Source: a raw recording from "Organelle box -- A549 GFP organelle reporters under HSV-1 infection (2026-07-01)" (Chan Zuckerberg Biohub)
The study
Live A549 human lung adenocarcinoma cells, each well carrying one GFP-tagged organelle marker, are left uninfected or given mCherry-tagged herpes simplex virus 1 (HSV-1) at MOI 3 and filmed on a spinning-disk confocal.

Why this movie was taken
It is one field of many in a collection pairing organelle markers with infection; nobody chose it for what it shows. This is infected well B3 (16 fields filmed); uninfected controls with the same marker are in well A3 (9 fields). Fields of one well may overlap and are not independent replicates. Top left: GFP-tagged SLC3A2, a plasma membrane marker, as a maximum projection that may not span the cells' whole depth. Top right: label-free phase reconstructed from brightfield, one plane. Bottom left: the virus's mCherry, which fills infected cells, one plane. Bottom right: Hoechst (DNA), one plane. Seven frames, at 0, 3, 6, 9, 12, 15 and 18 h after virus was added; 0.351 µm per pixel. Cells can move, divide or detach unseen between frames. Fluorescence is shown at gamma 0.7 with fixed contrast; the brightest parts can saturate. Bleaching, drift and focus are uncorrected.

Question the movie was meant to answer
What, if anything, happens to the plasma membrane marker, cell shape, nuclei and viral mCherry signal over 18 h after virus is added?

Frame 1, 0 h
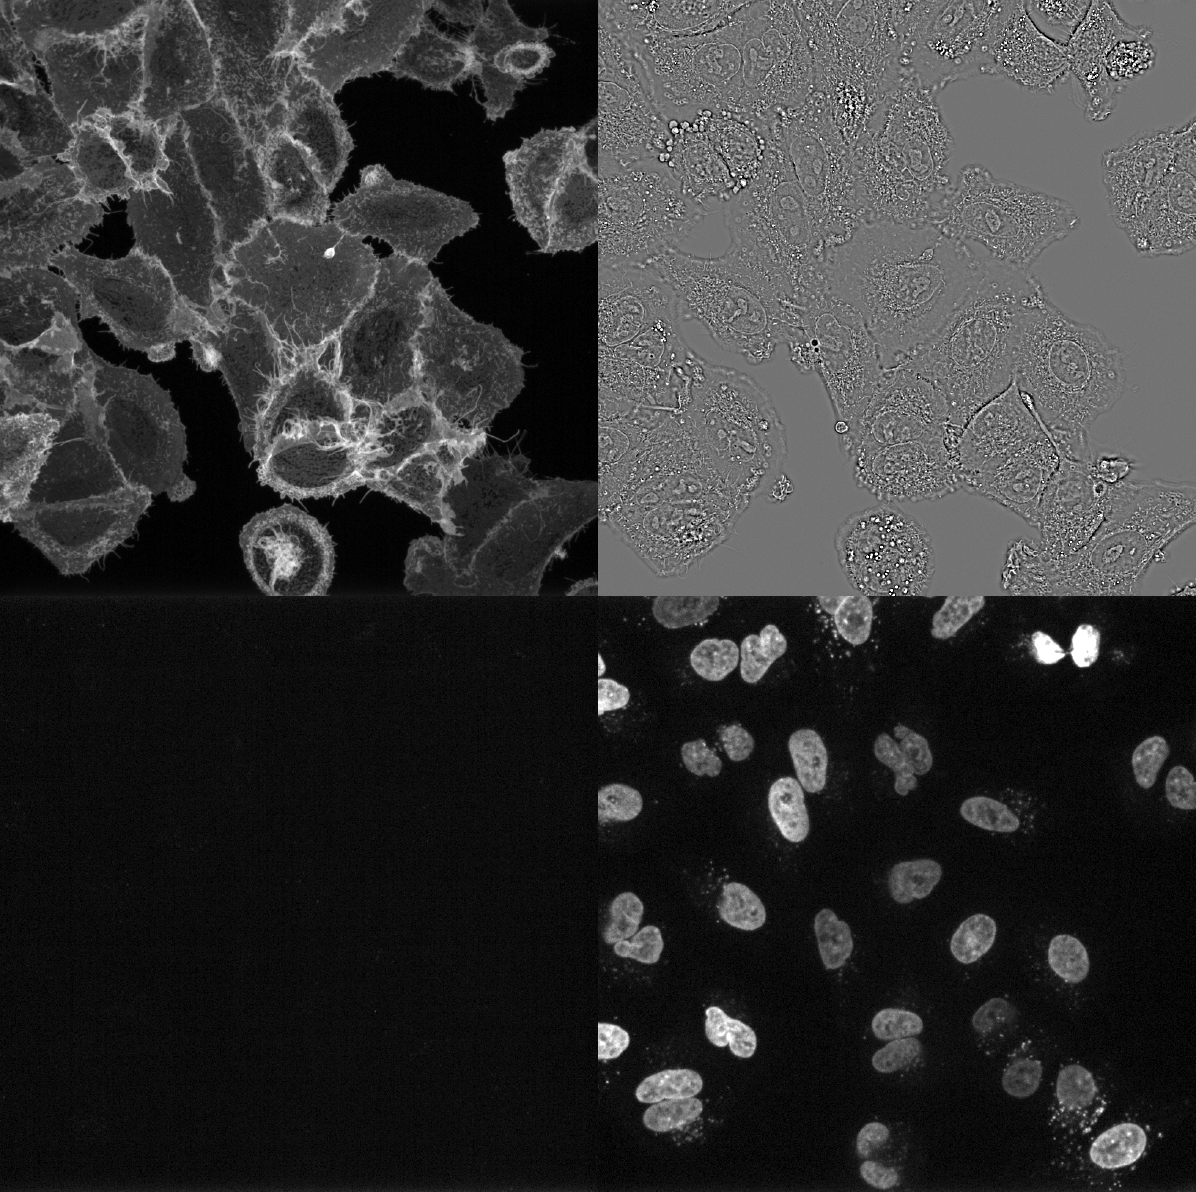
These A549 lung epithelial cells form a spread, patchy sheet, and the experiment asks how HSV-1 changes their surface, shape and nuclei. SLC3A2 (CD98hc) is the heavy chain that carries amino acid transporters such as LAT1 to the plasma membrane, and it also associates with integrins, so its tag reports on a surface tied to both nutrition and adhesion. From other work, HSV-1 fuses in through its glycoproteins, sends capsids to the nucleus and expresses genes in a cascade. Its replication compartments then push host chromatin aside, and many infected cells round up.

The cells are still at baseline: mCherry is at background everywhere, as expected before viral genes have been expressed, though this cannot show which cells have taken up virus. SLC3A2 lines cell borders and fine spikes, probably filopodia, microvilli or retraction fibres, and cells lie flat with broad margins. Most nuclei are smooth ovals with dark nucleoli, but several are lobed or paired, so irregular nuclei predate any viral effect. One compact, very bright pair joined by a thin DNA thread could be an abnormal division or a dying cell. A rounded, vesicle-filled cell with internal SLC3A2 also shows that some stress was already present. Faint perinuclear Hoechst specks may be dye in lysosomes or cytoplasmic DNA.

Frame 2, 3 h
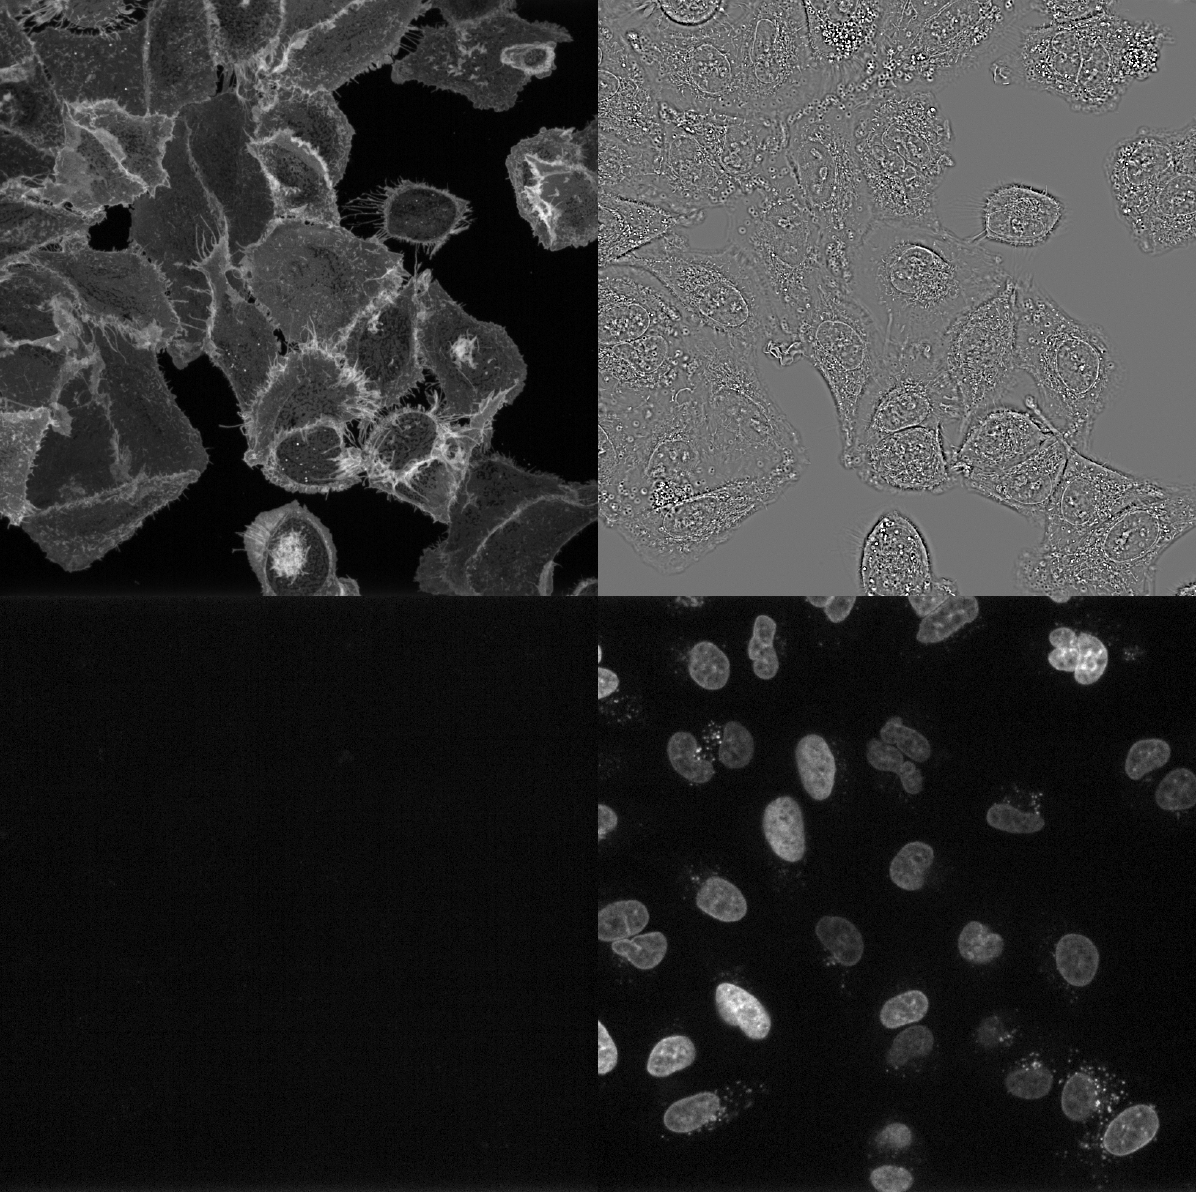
The cells are still moving and remodelling, with no detectable viral expression: mCherry stays at background. From other work, HSV-1 immediate-early genes can already be active at 3 h, so the reporter may simply lag, through late expression, fluorophore maturation or low signal.

The isolated cell beside the sheet has pulled in its flat margins, leaving SLC3A2-positive spikes, probably retraction fibres, while cells at the sheet's lower edge have spread. Ordinary motility or early infection could explain the contraction. SLC3A2 remains at borders, but bright patches now overlie a few cell bodies; the projection cannot separate surface ruffles from internalised protein.

The bright, DNA-bridged pair is now a dimmer, lobed cluster in a well-spread cell, which favours failed or abnormal division over the death I suggested. Another lobed nucleus has smoothed, so shape fluctuates without visible infection. Hoechst falls by more than a third across the field without obvious chromatin margination. Nuclei in uninfected wells hold their Hoechst over the same 3 h, so bleaching is an unlikely cause; dye dilution or export in this well, focus, or an early loosening of chromatin remain possible.

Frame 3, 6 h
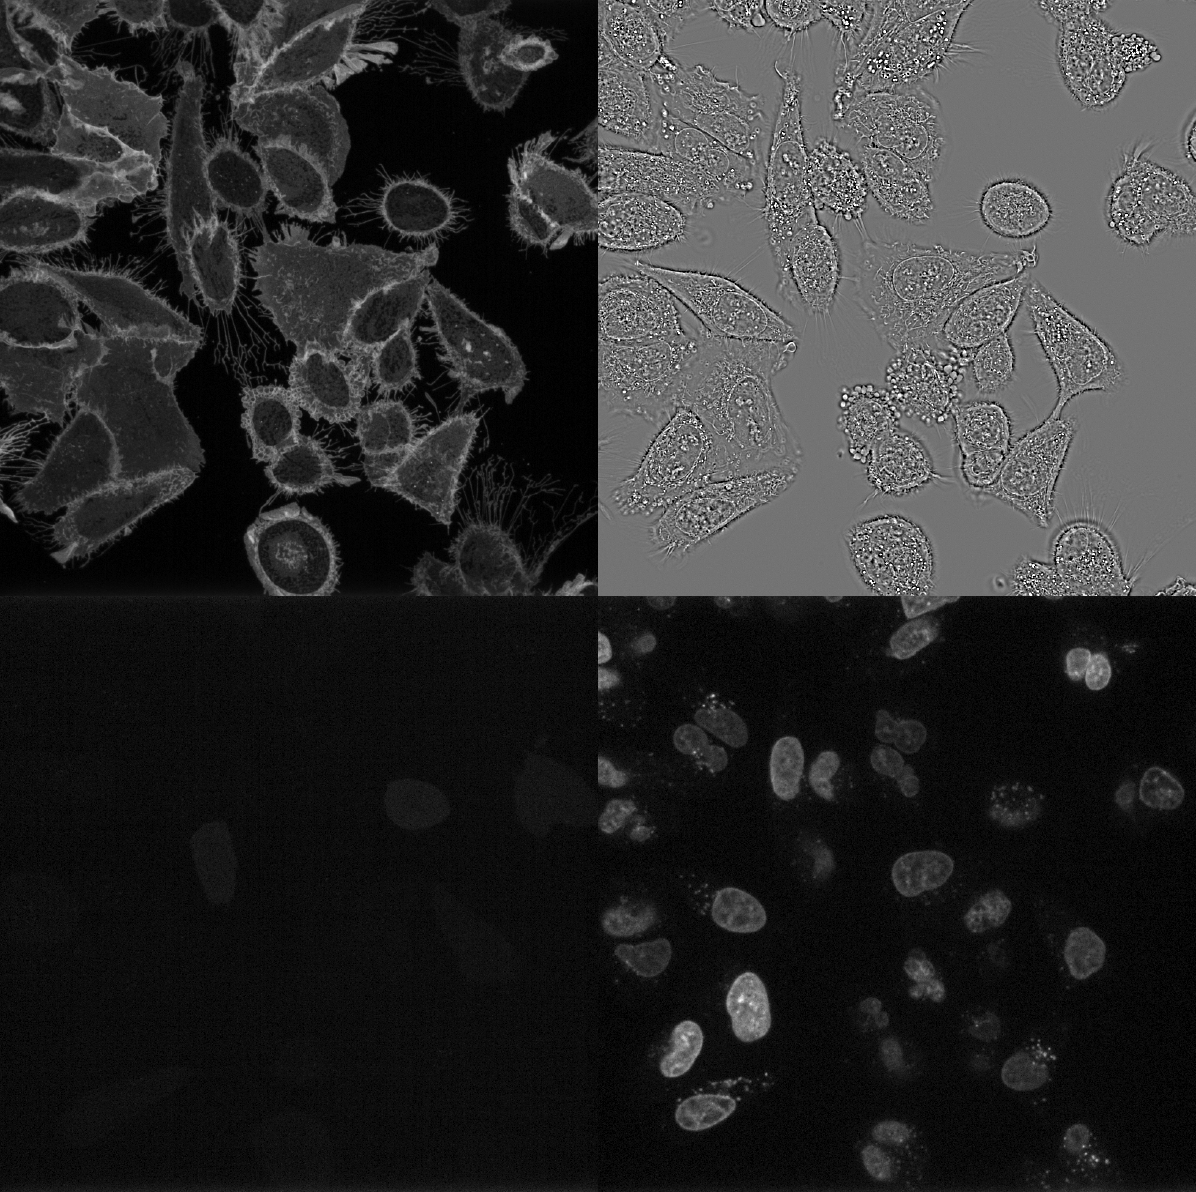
The sheet is coming apart as viral expression first becomes detectable. Many cells have pulled in their broad margins and lost contact with neighbours, trailing long SLC3A2-positive retraction fibres still anchored to the substrate. This fits weakened adhesion plus cortical contraction. Uninfected fields keep spreading over the same hours, so the change belongs to the infected well, although one well cannot separate virus from inoculum.

Faint mCherry now fills several cells, including the isolated cell that contracted by 3 h, so early infection becomes a likelier explanation for its retraction. Yet several rounded cells in the central lower cluster bear SLC3A2-lined blebs without clear mCherry; they may be infected below detection, or dying or stressed otherwise. Some flat cells persist, so the response is uneven.

SLC3A2 still outlines the surface, but its mean signal over the cells drops by nearly a third since 3 h, while uninfected cells lose at most about a tenth. Bleaching alone does not explain that; reduced surface protein or membrane lifted out of the projection could. In HSV-1-infected keratinocytes, viral pUL56 removes several other solute carriers from the surface by 6 h [PMC7539533]. One faintly positive elongated cell already shows Hoechst at the nuclear rim and in strands around dark spaces, probably early replication compartments; in Vero cells these coalesce around 4 h [PMC6832731].

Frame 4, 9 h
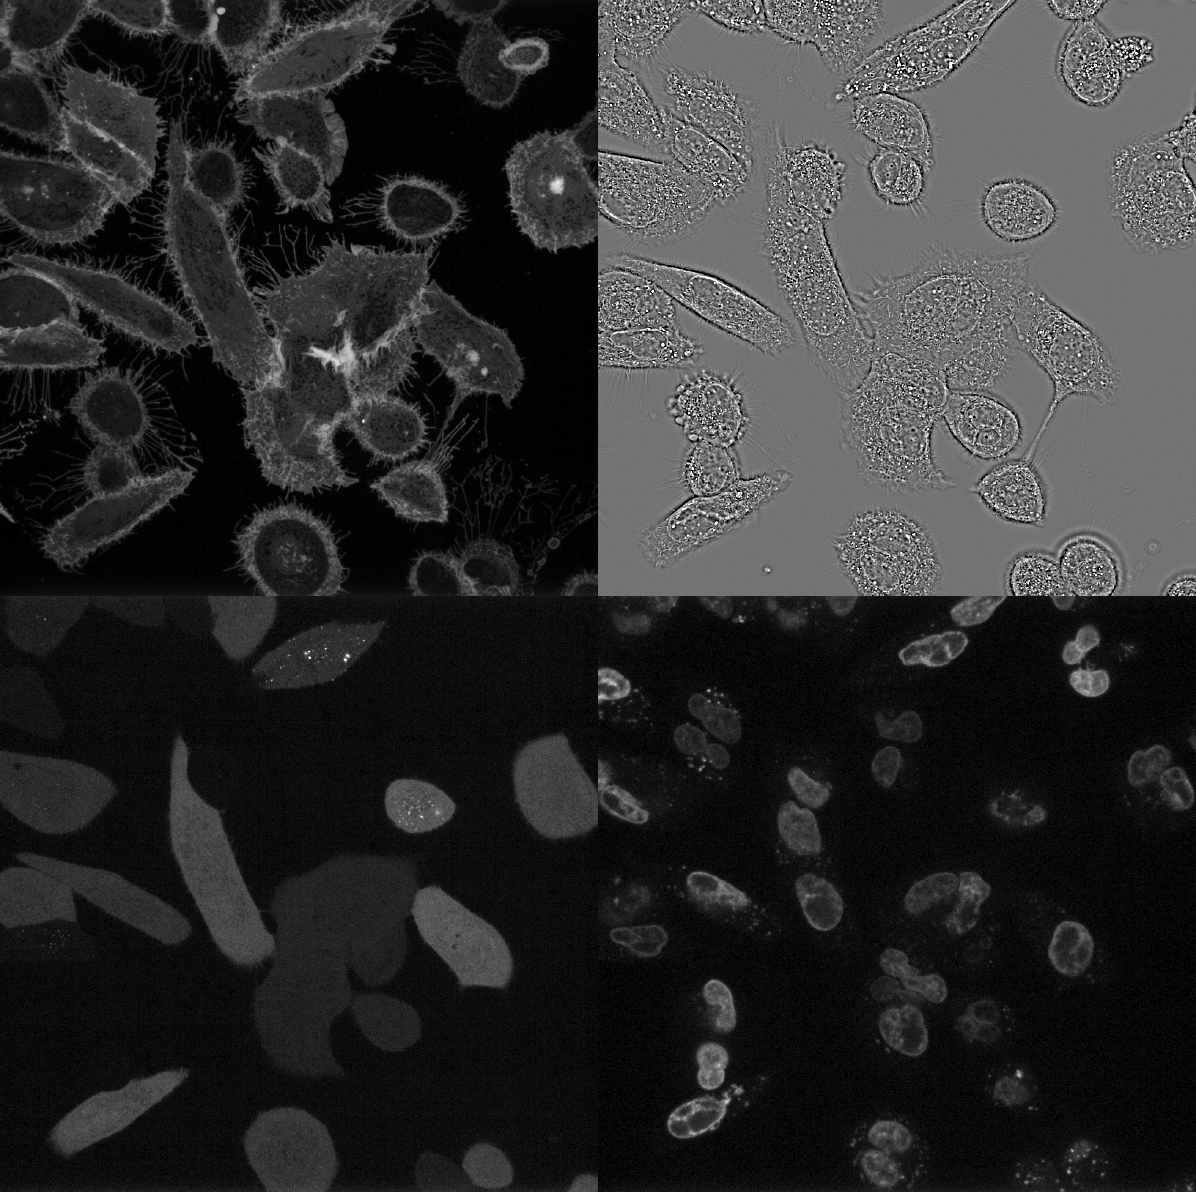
Viral expression has become widespread, and some neighbouring cells are probably fusing. The small mCherry-positive cell beside the elongated one no longer has its own border; one long cell now holds two nuclei and evenly spread mCherry. The cell pair at the sheet's far edge has lost the bright SLC3A2 seam between its two nuclei. In the central group, borders between several nuclei have vanished and SLC3A2 is piled up where cells met, perhaps leftover junctional membrane. Its low, similar mCherry proves little by itself, because a separate rounded cell alongside has the same level, and one lobe keeps an SLC3A2 ridge. HSV-1 glycoproteins on infected cell surfaces can drive fusion, although overlap or movement within 3 h remains possible. If so, some blebbed cells joined a spread mass rather than dying, as I had considered.

Chromatin now rims dark interiors in several mCherry-positive nuclei, extending the pattern first seen in one cell and fitting expanding replication compartments better than defocus. Flat mCherry-negative neighbours keep smoother nuclei, yet two newly rounded cells lack clear mCherry, so the reporter and rounding remain only loosely coupled. mCherry puncta in two positive cells may be lysosomes or aggregates.

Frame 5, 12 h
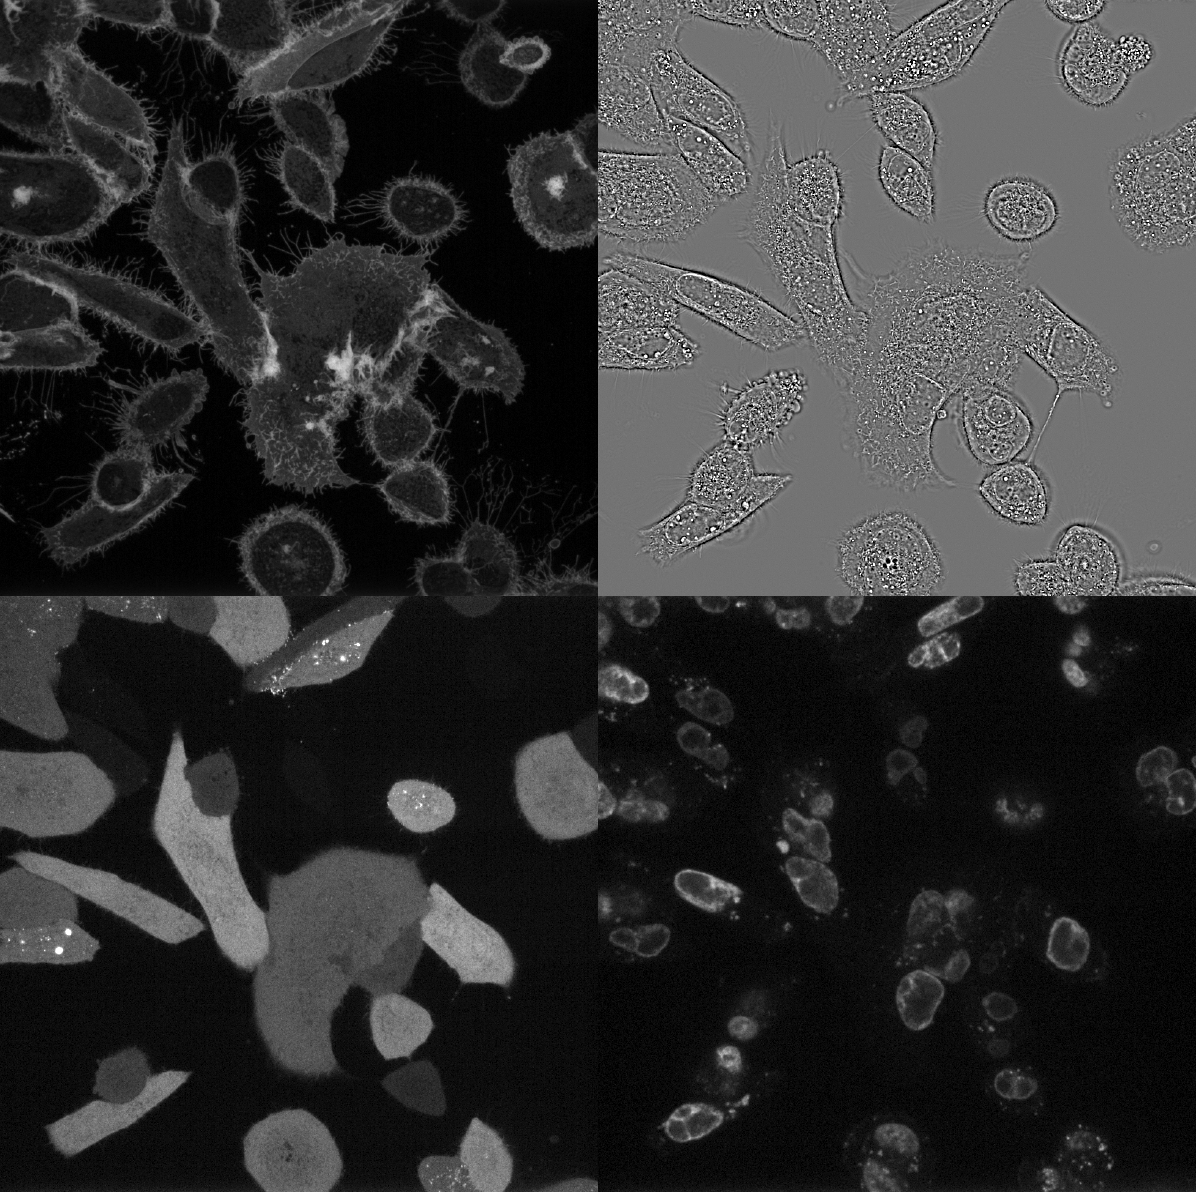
The infected cells are now building up viral protein at very different rates. mCherry rises in nearly every cell already positive at 9 h and appears in several that lacked it, including the rounded cell beside the elongated one and a rounded cell in the cluster below the sheet. Early rounding in these cells therefore probably preceded detectable reporter. The blebbed cell above that cluster has elongated without mCherry, which argues against terminal death.

The upper and lower parts of the central mass rise together to the same level, while the ridge-bounded lobe lags at about two thirds of it and the rounded neighbour that matched them at 9 h pulls well ahead. Shared cytoplasm explains such a matched rise better than independent infections, so fusion of the main mass gains support and the lobe is probably a separate cell.

SLC3A2 thickens where the mass meets its neighbours, and small spots inside one large cell gather into a single bright patch; folded, trapped or internalised membrane could each explain this. Several nuclei show chromatin confined to rims and strands around dark spaces, strengthening the case for replication compartments. mCherry puncta enlarge in some cells, probably through aggregation or lysosomal accumulation.

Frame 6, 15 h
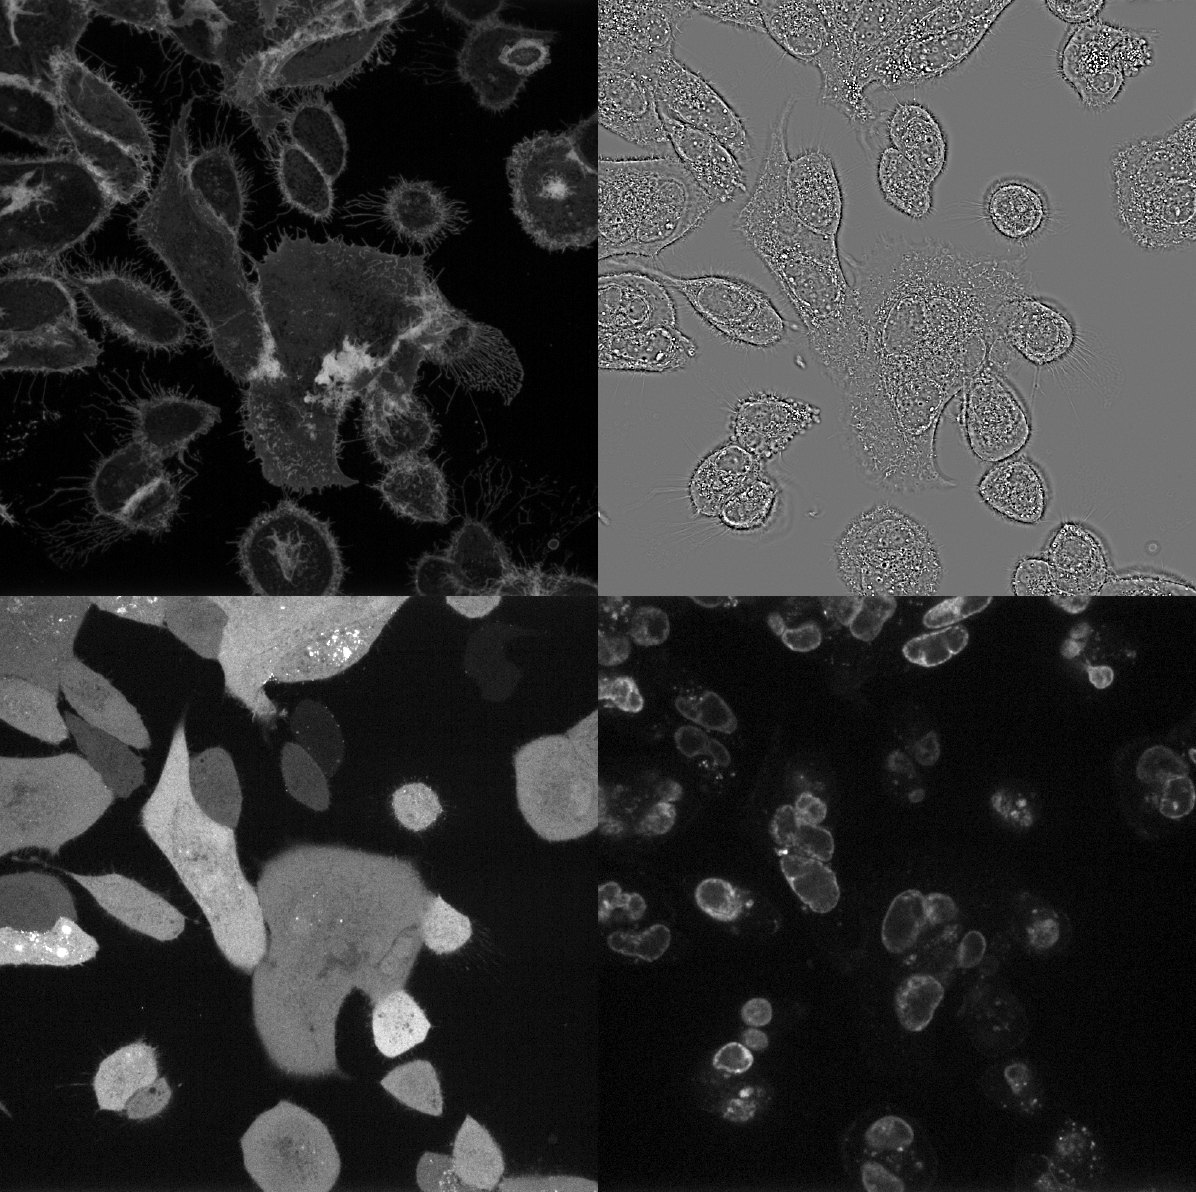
Viral protein keeps accumulating, and contents may be shared between some cells while others lose their hold on the substrate. Along the upper sheet, the weakly positive strip rises more than fourfold to match the bright cell beside it, faster than most cells, which fits cytosolic mixing through opened membranes. The puncta-rich cell on its other side stays dimmer, keeps its puncta and is still ringed by an SLC3A2 border, so it has probably not joined. The bright upper cell also pushes a short mCherry-filled process into the gap below. The lagging lobe of the central mass now matches the rest, but mCherry-poor clefts and SLC3A2 folds still bound it, so it has more likely caught up than fused.

The cell beside that mass contracts into a ball, leaving a fan of SLC3A2-positive retraction fibres, and the elongated cell in the cluster below the sheet appears to round too. Newly positive cells in the upper sheet suggest slower or secondary infection, yet the formerly blebbed cell remains negative.

SLC3A2 patches become larger or branched in several large cells. Some overlie mCherry-poor zones, suggesting folded or internal membrane that displaces cytosol, though the projection cannot place it. Rimmed nuclei persist without a clear new stage.

